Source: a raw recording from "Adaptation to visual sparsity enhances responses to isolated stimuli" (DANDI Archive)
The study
The authors image genetically targeted neurons of the motion-vision pathways in living, head-fixed fruit flies by two-photon microscopy while the fly views light and dark patterns. They ask whether and how these neurons adapt to stimulus sparsity, that is, whether contrast changes are rare and isolated or dense.

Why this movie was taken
It is one of many recordings across cell types (others listed include Tm1 and L3), not chosen for what it shows. Mi1 neurons, ON-pathway medulla cells, express GCaMP6f (brighter = more calcium; genotype listed as +;UASGC6f;R19F01) in a female Drosophila, 2-7 days old. One optic-lobe plane. Top: fluorescence. Bottom: difference from each pixel's clip median (grey none, white brighter, black dimmer). The clip is one minute, starting 10.0 min into a 15 min recording; 195 frames, each averaging 4 raw frames, about 0.31 s apart if the stated 13 frames/s is right (the file also lists 3). Background subtracted and smoothed; no bleaching correction added. Stimulus identity and times, scale and orientation are not recorded. Speckle is photon noise; paired black and white edges may be tissue motion; faint stripes may be stray stimulus light. No structures are labelled.

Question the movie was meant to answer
Does calcium in Mi1 neurons change during visual stimulation, and if so where, when and in which direction?

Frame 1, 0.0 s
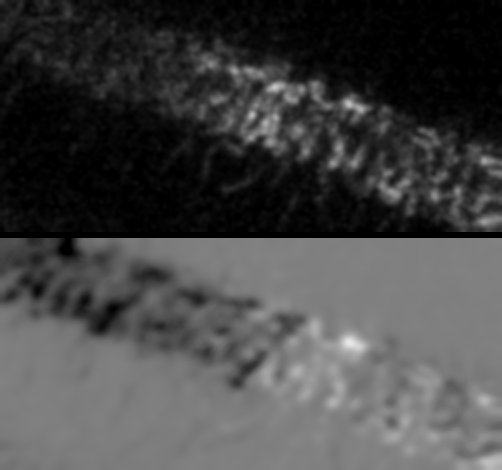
Mi1 neurons repeat once per column across the medulla, so the band is a sheet of neighbouring Mi1 arbors in which position along its length corresponds to position in visual space. The short, bright GCaMP6f-filled profiles crossing the band are probably neurites and layered terminals of individual columns. Thin, faint processes leave one edge, but without labelled layers I cannot say which.

In other work, photoreceptors excite lamina cells such as L1 when light falls away, and L1 releases glutamate; driving L1 directly lowers Mi1 calcium [PMC6079023]. Brightening quiets L1, Mi1 depolarises and its calcium rises. Glutamate-gated chloride channels are required for this somewhere in the circuit, but not in Mi1 itself, and GABA also contributes [PMC6845231], so L1 inhibition is shorthand for several converging inputs. Mi1 then drives T4, the ON motion detectors. The experiment asks whether such responses depend on how rare or dense contrast changes are.

At this moment calcium is unequal along the sheet. Columns toward one end are dim, nearly 80% below their own minute-long median, while columns just past the middle are above theirs and those farther on are near theirs, with one strong spot near the band's edge. Contiguous groups with opposite signs would fit light and dark regions of the visual field, with the dim columns probably seeing darkness. Bleaching alone would not readily make both signs, but slow tissue drift could contribute, and one frame cannot show timing.

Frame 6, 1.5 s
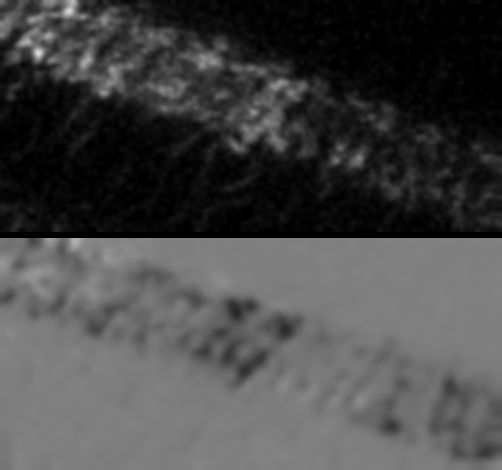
Mi1 calcium is rising and falling in groups of columns within a second, too quickly and too locally for the slow drift or bleaching considered earlier. Columns at the initially dim end brighten by 0.3 s, dim again by 0.9 s and recover by 1.2 s. By 1.5 s those nearest that end are above their median, while columns nearer the middle have slipped further below theirs. At the opposite end, calcium falls from its early high level with only small fluctuations, and the strong edge spot is gone. Fine processes beside the dim end also become easier to see during its bright phases, so the signal probably extends into thinner neurites.

This fits repeated local brightening seen by one group of columns, each time lifting glutamatergic inhibition, while the other group's response decays. Most of the first rises only return toward the median, so the starting dimness was a brief low. Without stimulus times, I cannot tell flicker from a moving pattern.

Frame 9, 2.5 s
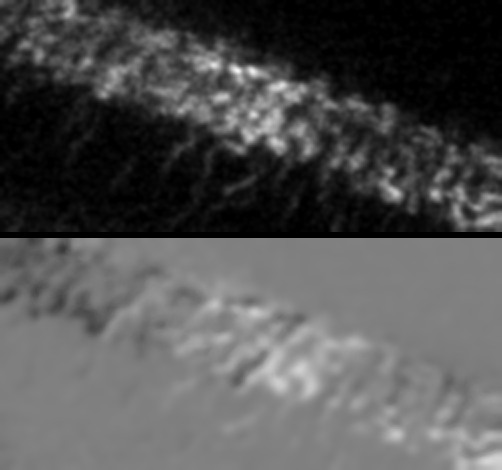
Mi1 activity moves to other columns of the medulla: the end that was active at 1.5 s goes quiet while the middle and the opposite end switch on. Columns at the first end drop below their median by 1.8 s and stay there. At 2.2 s calcium jumps at the far opposite end, while columns just past the middle, already edging up at 1.8 s, climb further. By 2.5 s the middle columns, low until then, rise too, and fine processes beside them brighten.

Each group probably saw its own part of the visual field lighten, relieving L1's glutamatergic inhibition, while the quiet columns probably saw it darken. Two separated groups rise before the columns between them, so a single edge sweeping across is unlikely; several patches or bars changing at different times fit better. Small tissue shifts may explain the thin dark strip persisting beside bright neurites in the middle, but not gains spread over many columns.

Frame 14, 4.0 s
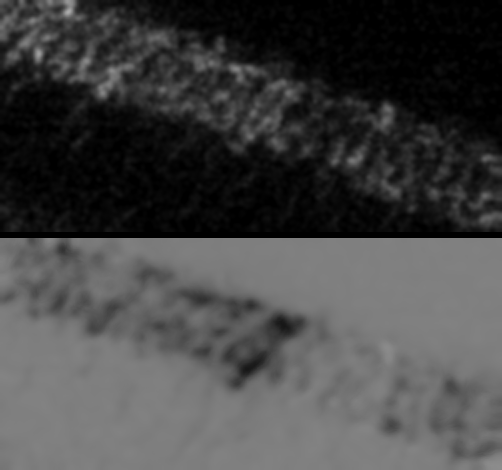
Mi1 calcium now cycles through part of the sheet in a repeating order: middle columns first, then the end that was quiet at 2.5 s, then a low. That end rises at 2.8 s as the columns nearest the mid-sheet border fall, and the half is about 30% below its median by 3.1 s. The border and middle partly recover at 3.4 s, the end follows at 3.7 s, and by 4.0 s all are low, with the fine processes nearly invisible. Columns just past the middle follow a course of their own, high at 2.8 and 3.4 s, but by 4.0 s they and the far end have also dropped 20–40% below their medians; their dimmer baseline makes that loss look smaller than it is. The fall at 4.0 s is therefore sheet-wide, and only the earlier alternation argues against dimming or a focus shift.

This order suggests light reaching neighbouring parts of visual space in turn, so repeated motion across this half of the sheet is plausible, though sampling could disguise a faster rhythm. The second round is weaker, perhaps from adaptation or weaker light changes, and the shared low afterwards suggests that much of the visual field darkened.

The thin dark strip in the middle keeps its place as calcium rises and falls around it, with bright edges alongside, so a small tissue offset remains its likeliest cause.

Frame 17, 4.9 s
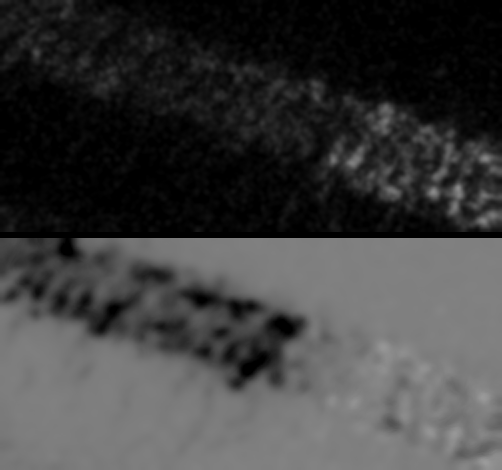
Mi1 columns in the two halves of the sheet part company after a shared loss. Calcium keeps falling everywhere at 4.3 s. In the half with the more conspicuous fine processes it sinks steeply to about 75–80% below median at 4.6 s, then levels off, and even the thin processes drop below their median. The other half bottoms out earlier and less deeply, about 20–60% down, and at 4.9 s it turns around: most of its columns climb back to about their median, while those immediately past the mid-sheet border remain nearly half below.

The silenced columns probably face a broad region that stayed dark, keeping L1's inhibition on while calcium is cleared and GCaMP6f unbinds. The rising columns probably see light arriving, perhaps moving inward from the far part of their field, though separate patches switching on would look similar. Neurites keep their positions, and one half gaining while the other stays at its floor argues against refocusing. Bright columns have more signal to lose, which exaggerates the sharp mid-sheet border.

The low at 4.0 s was only the start of a deeper fall, and the missing third round weakens my regular-cycle reading.

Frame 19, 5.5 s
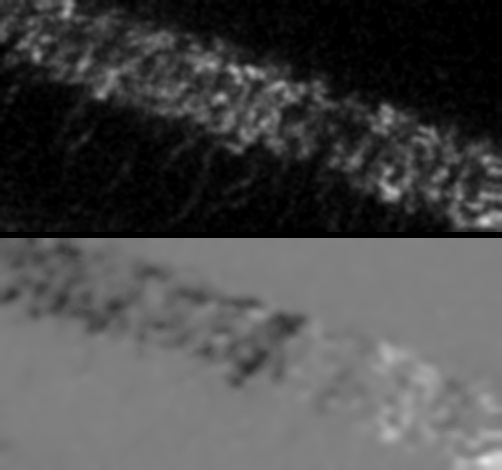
Mi1 columns in the silenced half switch back on in sequence. Calcium jumps at 5.2 s in the columns nearest the mid-sheet border, from about 80% to 40% below median, while those toward the end stay at their floor; by 5.5 s the end columns follow. Fine processes reappear beside each group as it activates, so the calcium rise probably reaches thin neurites too. Both groups are still mostly below their median, with the border columns only slightly higher at 5.5 s than at 5.2 s, so this is a partial recovery from a deep low.

Middle-then-end is the order seen in the two earlier rounds, so the pause at 4.9 s did not end that pattern, though its spacing is irregular. Light probably reached neighbouring parts of the visual field in turn, releasing each group from L1's inhibition. The far part of the sheet, which began rising at 4.9 s, strengthens further and is now above its median, while the columns just past the middle are only back to theirs. With gains under way on both sides of mid-sheet, an expanding bright region or separate patches fit better than one edge moving in one direction.

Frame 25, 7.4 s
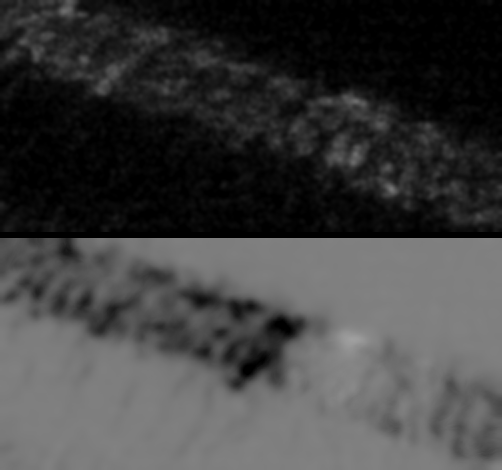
Mi1 activity withdraws from most of the sheet, except for a few columns just past the middle that fire briefly. The far opposite end drops at 5.8 s and stays low, while the half bordered by fine processes recovers. That half's end columns peak at 6.5–6.8 s, just as the border columns begin to sink; by 7.1 s the end falls too, and at 7.4 s even the thin processes are below their median. Silence thus follows the same middle-then-end order as activation, as expected if a light region and then a dark one crossed this part of visual space.

The small group brightens near the band's process-bearing edge at 6.5 s and near both edges by 7.1 s, then fades. A local light patch probably lifted L1's inhibition there; the later spot could be another layer of the same columns or their neighbours.

The opposite half fell while the first was still recovering, so the expanding bright region I suggested at 5.5 s now looks unlikely.

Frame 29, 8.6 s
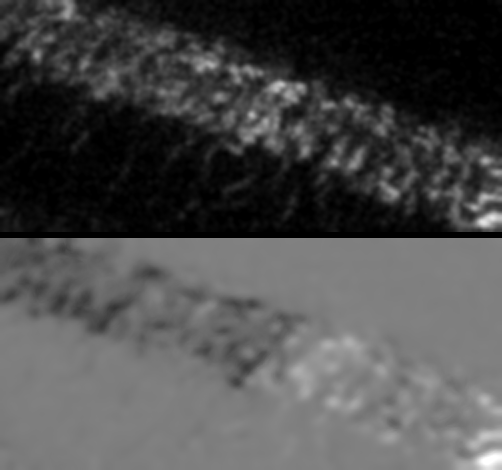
Mi1 neurons across nearly the whole sheet fall silent and then switch on almost together. Calcium keeps draining until 8.0 s, when even the small group that fired at 7.1 s has faded and most columns are at or below their median. At 8.3 s that same group just past the middle rises first, while the process-bearing half gains only slightly and the far opposite end stays low. By 8.6 s activity has jumped on both sides: the middle columns approach their median, the far end exceeds it with one very strong patch, and the other end recovers least.

Probably much of the visual field darkened, then lightened, releasing many columns from L1's glutamate inhibition within two samples. Spread outward from one group could mean expanding light or separate patches; 0.3 s sampling cannot decide. Thin processes reappear at 8.3 s, before the bordering columns fully recover. A focus change could add some sharpness, but not the staggered order.

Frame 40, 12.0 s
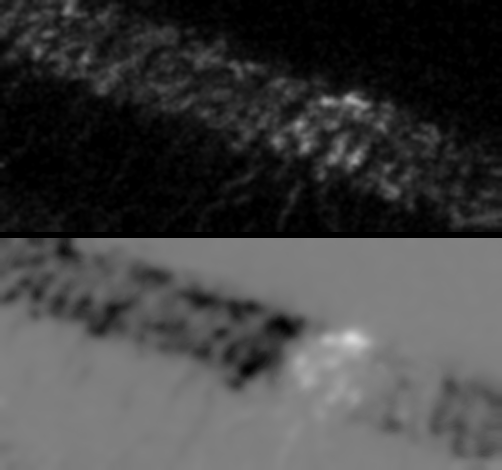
Mi1 calcium now switches in blocks of columns with fixed borders. The process-bearing half rises from its low at 8.6 s to or above its median by 9.2–9.8 s. It then falls steeply, border columns first at 10.5 s and end columns by 10.8 s, recovers toward its median by 11.4 s and is deeply low again at 12.0 s. Columns just past the middle follow another course: they are near median at 9.2 s, up at 9.8 s, down at 10.5 s and strongly active at 12.0 s, with a fine process beside them brightening too. The far end loses its strong patch and is mostly low from 10.5 s.

Each block probably sees a separate patch or bar, with darkness restoring L1's inhibition on one while light relieves it on its neighbour. Surround inhibition could sharpen the border. Because that border stays put, the repeated motion I proposed now looks less likely than patches changing in place, despite the recurring middle-then-end silencing. Fine paired stripes at 9.2 s suggest slight tissue movement, which cannot explain these opposite changes.

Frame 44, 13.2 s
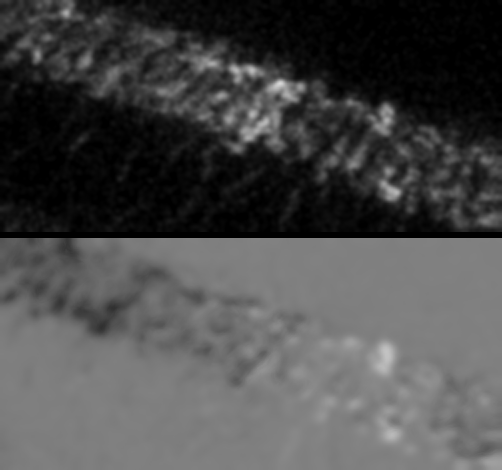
Mi1 activity passes from one group of columns to its neighbours, while the silenced half recovers unevenly. Columns just past the middle lose most of their calcium gain within one sample, by 12.3 s, fast enough that their drive had probably already ended and GCaMP6f was unbinding. Spots slightly farther toward the far end emerge by 12.6 s, near both edges of the band, and strengthen through 13.2 s. Their joint rise favours two layers of the same columns, or neighbours sharing one light patch. The far end also climbs from its low, mostly nearing its median by 13.2 s.

In the process-bearing half, the border columns start recovering at 12.6 s, are about a quarter below median by 12.9 s and near it by 13.2 s, whereas the end columns remain nearly half below. Light probably relieved L1's inhibition nearest the border first. Middle-then-end recovery therefore recurs, though separate patches could produce it. The blocks are less uniform than I described at 12.0 s, since inner and outer columns past the border now diverge. Thin paired lines in the middle at 13.2 s probably reflect slight tissue movement.

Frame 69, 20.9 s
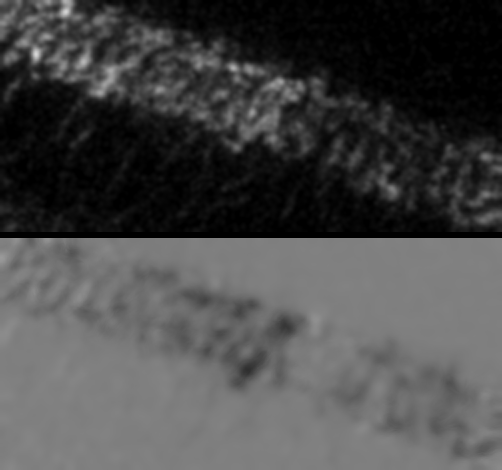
Mi1 columns within the process-bearing half now switch partly independently, so treating that half as one block at 12.0 s was too coarse. The border and middle columns regain their median by about 14 s and stay close to it, apart from a brief fall to half their median at 15.1 s. The end columns recover later and less: some 20–50% below median from 14.5 to 17.8 s, with a short return at 16.3 s, and back near it by 18.5 s. At 19.7–20.0 s border, middle and end are all close to median, and by 20.9 s the border and middle have dipped by about a third while the end falls less.

Columns just past the border pulse rather than stay active, high at 12.0, 15.4–16.0 and again about 19 s; their outer neighbours stay raised through 15.7 s and fade by 17.8 s. The far end is low at 14.5 s, active at 15.7 s, low at 16.3–17.2 s and active again at 18.5–18.8 s. At 16.0 s most of the sheet except the end brightens together.

These shifting combinations fit several patches of visual space lightening and darkening separately, each lifting or restoring L1's inhibition. They weaken the middle-then-end rule, although the end's lagging recovery still follows it. Repeated recovery argues against bleaching as the main cause; fine stripes among the end columns at 20.9 s may be slight tissue movement.

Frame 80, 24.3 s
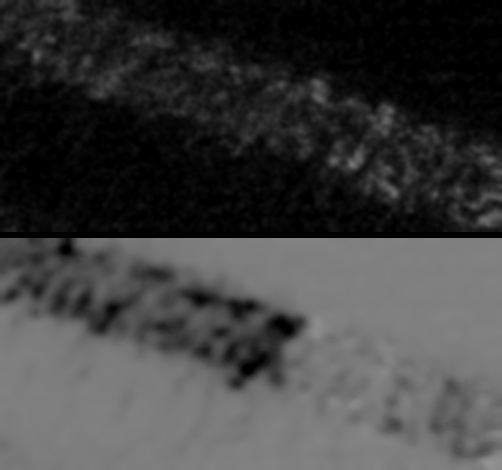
Mi1 columns in the process-bearing half alternate briefly, and then the whole sheet begins to lose calcium. After a shared dip at 21.8 s, when most groups are 40–50% below median, the middle and border columns partly recover at 22.2 s, dip at 22.8 s and return to slightly above median by 23.1 s, while the end columns stay low. By 23.7 s the border has fallen to about half and the end has partly recovered. By 24.3 s the entire half is more than 70% below median and the thin processes have vanished. This recalls the middle, end, then joint low order at 2.5–4.0 s, so a recurring sequence remains possible alongside independent patches.

The far end only reaches its median at 22.8 s and is half below it by 23.7 s. Columns just past the border are about a fifth below theirs at 24.3 s and drifting down. The loss is thus shared but very unequal in depth, which a uniform laser change would not give; darkness probably restored L1's inhibition across a broad region, deepest for the process-bearing half.

That half could fall far below its level at 20.9 s, so these neurons still held calcium then. Continuing stimulation could have maintained it, so this does not show that resting Mi1 cells keep calcium up.

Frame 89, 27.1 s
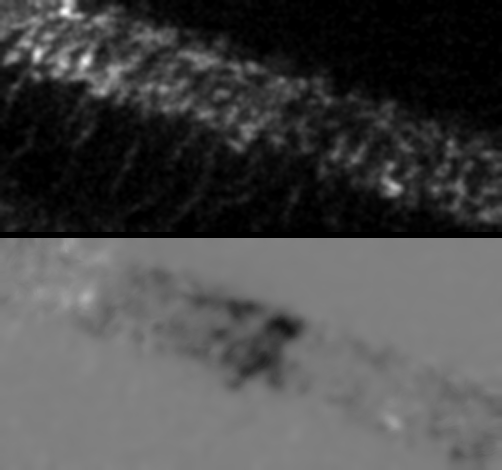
Mi1 neurons across the whole sheet fall silent, then regain calcium from the process-bearing end inward. By 25.5 s that half is 86–88% below its median, lower than at any earlier moment, and the columns beyond the border, which seemed spared at 24.3 s, have lost 50–70% as well. The signal then stays flat, so the cells have probably reached a calcium floor: broad darkness, or a pause between stimuli, would keep L1's inhibition on everywhere.

The far end breaks the silence alone at 25.8 s, reaching its median, and has subsided by 26.5 s, just as the opposite end begins to rise and its thin processes reappear. By 27.1 s the end is about at its median, the middle about a quarter below and the border columns half below. A small spot between the border and far end also brightens by 27.1 s. This end-to-border gradient reverses the middle-then-end recovery seen before, so that order is not a fixed property of the circuit. Light moving the other way, or patches brightening separately, would both fit.

Paired stripes across the sheet at 26.5 s mark a tissue shift that does not reverse: the neurites reappear slightly displaced, by a fraction of a neurite's width, with a somewhat different pattern. The plane sampled may therefore have changed during the silence, and brightness before and after it is not strictly comparable.

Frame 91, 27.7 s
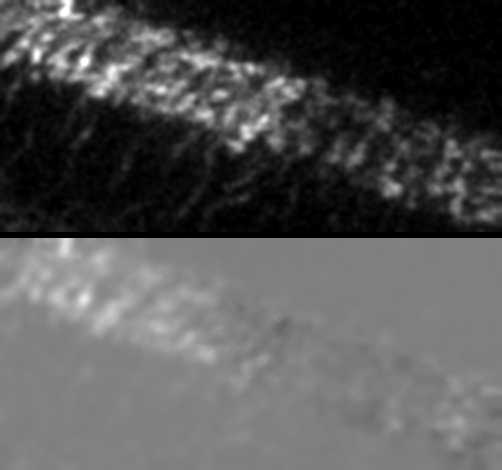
Mi1 columns in the process-bearing half complete their inward recovery: the calcium rise that began at the end at 26.5 s now reaches the border. By 27.4 s the end and middle columns cross above their median, while the border columns make a large jump but remain low. By 27.7 s end and middle are about a third above median, higher than at any time since the movie began, and the border has reached its own. The border's late, steep gain suggests its drive arrived later, rather than that it simply started from a deeper low.

Light probably spread across this part of visual space within about a second, lifting L1's inhibition on each column in turn; patches switching on in sequence remain possible. The end keeps climbing, so its drive probably persists, though GCaMP6f's slow kinetics could prolong the rise.

The rest of the sheet recovers too. Columns just past the border and the far end both climb from about 20–30% below to their medians by 27.7 s, later and less steeply than the process-bearing end. A single front reaching beyond the border is therefore possible, and so is one general return of light. The slight change of plane since the silence may add to the new brightness, but not to its order along the sheet.

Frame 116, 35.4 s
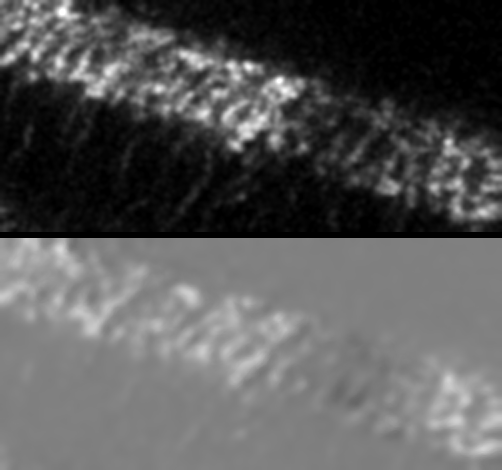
Mi1 columns across the process-bearing half settle at a new, higher level of calcium after the silence. The end columns never fall below their median, dipping only to about it at 30.8 s; on average they carry well over 1.5 times the signal of the first 24 s, and their swings are much shallower. The border and middle columns share this level but dip slightly below median at 32.0–32.9 s, then rise well above it by 34.2 s. Longer or denser brightening, or a brighter mean level, would lift L1's inhibition more steadily. The neurites also look slightly different from before the silence, so a change of imaging plane probably adds to the step.

Farther along, activity still switches off and on. The far end flashes at 28.9 and 30.5 s, is low at 31.4 s, returns briefly at 32.0 s, is low again at 32.9 s and peaks strongly at 35.1 s. Columns just past the border are the lowest, nearly half below median at 31.4 and 32.9 s, and recover by 34.2 s. The far end's repeated pulses in the same neurites argue against bleaching and fit patches of light returning every second or two.

Silence spans the mid-sheet border at 32.9 s, so that border does not always separate active from quiet columns; the brightness step there probably reflects baseline calcium, expression or focal depth.

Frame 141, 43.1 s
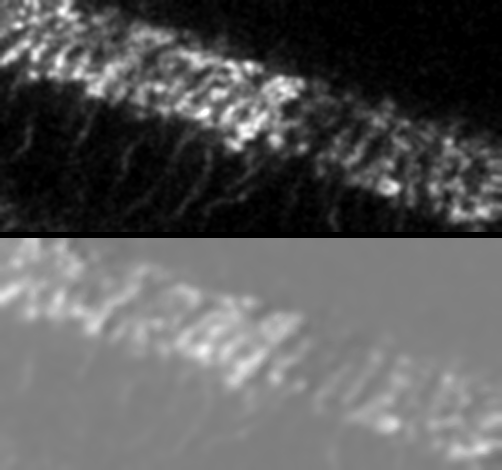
Mi1 columns just past the mid-sheet border produce the interval's strongest response. Near or slightly below their median at 35.4–36.3 s, they jump at 37.5 s, reach about three times it at 38.5 s and stay raised until about 42.5 s, with only a narrow group of neurites involved. Such a lasting local rise fits one light patch held over, or repeatedly revisiting, those columns' part of visual space, lifting L1's inhibition there. The neurite pattern drifts slightly at the same time, so a small change of plane may add to it, but neurites on either side do not brighten alike.

The process-bearing half keeps calcium at or above its median throughout. It dips to about median at the end at 39.1 s, recovers by 40–41 s, and a second, local dip at the end and intermediate columns at 42.5 s comes as border and far columns peak. The far end pulses at 35.1, 36.6 and 38.5 s, quiets around 40 s, and returns strongly at 41.2 and 42.5 s. By 43.1 s activity is above median almost everywhere, least in the columns just past the border, and an isolated spot near the far end is bright.

Light probably still acts patch by patch, but without the deep, broad silences of the first half-minute. Longer or more frequent brightening could keep calcium up. Repeated return of activity again argues against bleaching.

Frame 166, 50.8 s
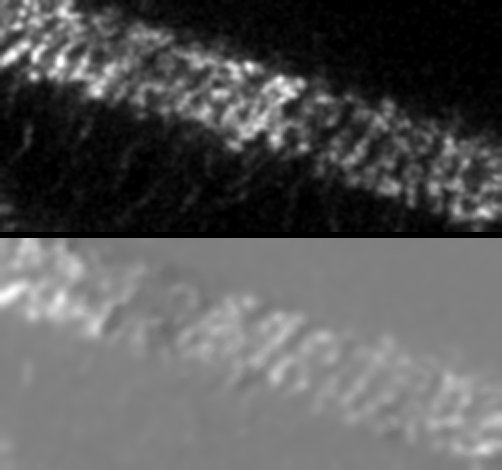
Mi1 columns between the process-bearing end and the middle twice lose calcium while their neighbours follow different courses. These intermediate columns fall below their median at 44.3 s, recover by 45.5 s, stay mostly active through 50.2 s and fall back to about median by 50.8 s. The outermost end columns, which dipped a sample earlier, are again well above median at 50.8 s, so dark patches probably restored L1's inhibition locally, reaching the end first. Thin processes fade during both dips and return between them, so their visibility follows calcium.

Two neighbouring groups past the border are distinct. The outer one is high at 43.7–44.3 s, near median at 46–47 s and raised again by 49–51 s. The inner one is slightly low at 44.3 s, raised at 47.4–48.0 s and strongest at 49.2–50.5 s, more than double its median. Their differing time courses fit neighbouring light patches, though a moving pattern sampled this coarsely could too.

The far end pulses repeatedly, at 45.2, 47.4–48.0, 49.2 and 50.5 s, joined at 49.2–49.5 s by the isolated spot beside it. At 50.5 s nearly everything from the border to the far end is high while the process-bearing end dips to its median, opposite changes that a laser or whole-sheet focus change would not give. Paired lines along the middle's outer edge at 46.8–48.3 s suggest slight tissue movement.

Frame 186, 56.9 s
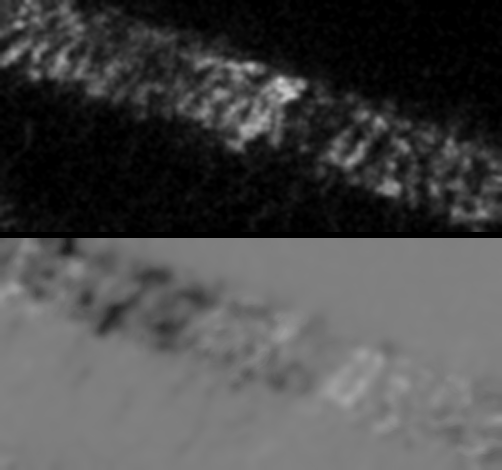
Mi1 columns across the process-bearing half hold high calcium for several seconds, then lose it within about a second. The intermediate columns, near median at 50.8 s, are well above it by 52.9 s, and the end reaches its highest level of the movie, over 80% above median, at 52.3–52.9 s. The half stays active through 56.3 s. At 56.6 s the intermediate and middle columns are first to drop below median; by 56.9 s they are over 40% below, the end about a quarter below and the border slightly below, and the thin processes have nearly vanished. Darkness probably restored L1's inhibition broadly but not simultaneously; this speed fits calcium clearance and GCaMP6f unbinding.

Columns just past the border decline to about their median by 53.8 s and stay there, while the next group outward rises from 52.3 s, pulses through 56.3 s and is still slightly raised at 56.9 s. The far end fades at 55.7 s, flashes back to nearly twice its median at 56.3 s together with that outward group, and then falls with the rest. The loss thus spreads over nearly the whole sheet within two samples of a strong flash, but unequally, so a focus or laser change alone is unlikely.

Deep lows therefore return, which suggests that the sustained activity since about 27.7 s was set by the stimulus rather than being lasting adaptation.

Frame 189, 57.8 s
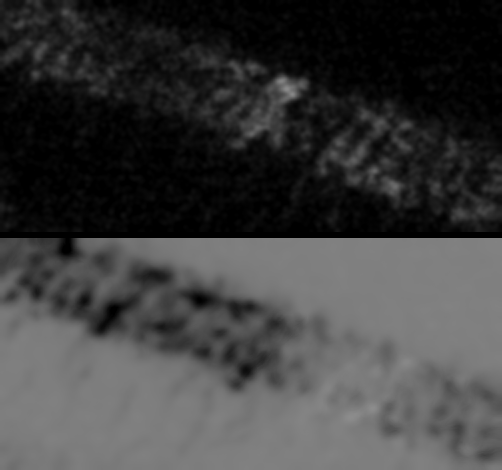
Mi1 columns across the process-bearing half keep losing calcium until the whole half is silent. The intermediate columns, already low at 56.9 s, sink to over 75% below median by 57.8 s. The end follows, and the border columns are last, still darkening at 57.8 s. This staggered spread in both directions suggests that darkness reached neighbouring parts of visual space at slightly different times, restoring L1's inhibition on each, although brighter border columns may simply take longer to drain. End and middle columns each lose about a quarter to a third of their remaining signal per sample, a shared pace that suggests calcium clearance and GCaMP6f unbinding set the fall once drive has stopped. It slows toward 57.8 s at the end, as expected near a floor.

The columns just past the border drain with it, to about half their median, and the far end falls as deeply. Only the next group outward is spared, losing its excess by 57.2 s and then holding within a fifth of its median. Most of the sheet is therefore dark at once, and a brief focus or laser change could contribute to the step at 57.2 s, but the spared group, and the border's continued fall beside it, would not follow from such a change.

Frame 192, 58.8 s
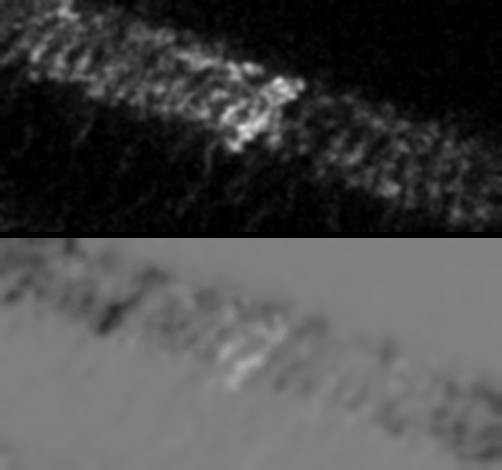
Mi1 columns in the silenced half switch back on from the end toward the border, within about 0.6 s. They hold near their floor through 58.2 s, when nearly the whole sheet is low. By 58.5 s the end columns jump from about 75% to a third below their median, with a few neurites reaching it, while the middle and border remain deeply low. By 58.8 s the middle is about a quarter below median and the border has regained its own, a few of its neurites brighter still, as the end slips slightly. Thin processes reappear, first faintly at 58.5 s.

This repeats the end-to-border order of 26.5–27.7 s, but faster, and this time the end does not keep climbing. Light probably reached the border's part of visual space after the end's, lifting L1's inhibition in turn, and may already have weakened at the end. One intermediate neurite stays low throughout, so separate patches fit as well as a passing bright region.

Columns toward the far end rise weakly at 58.5 s and those at the far end fade by 58.8 s, just as the border jumps, which argues against refocusing.

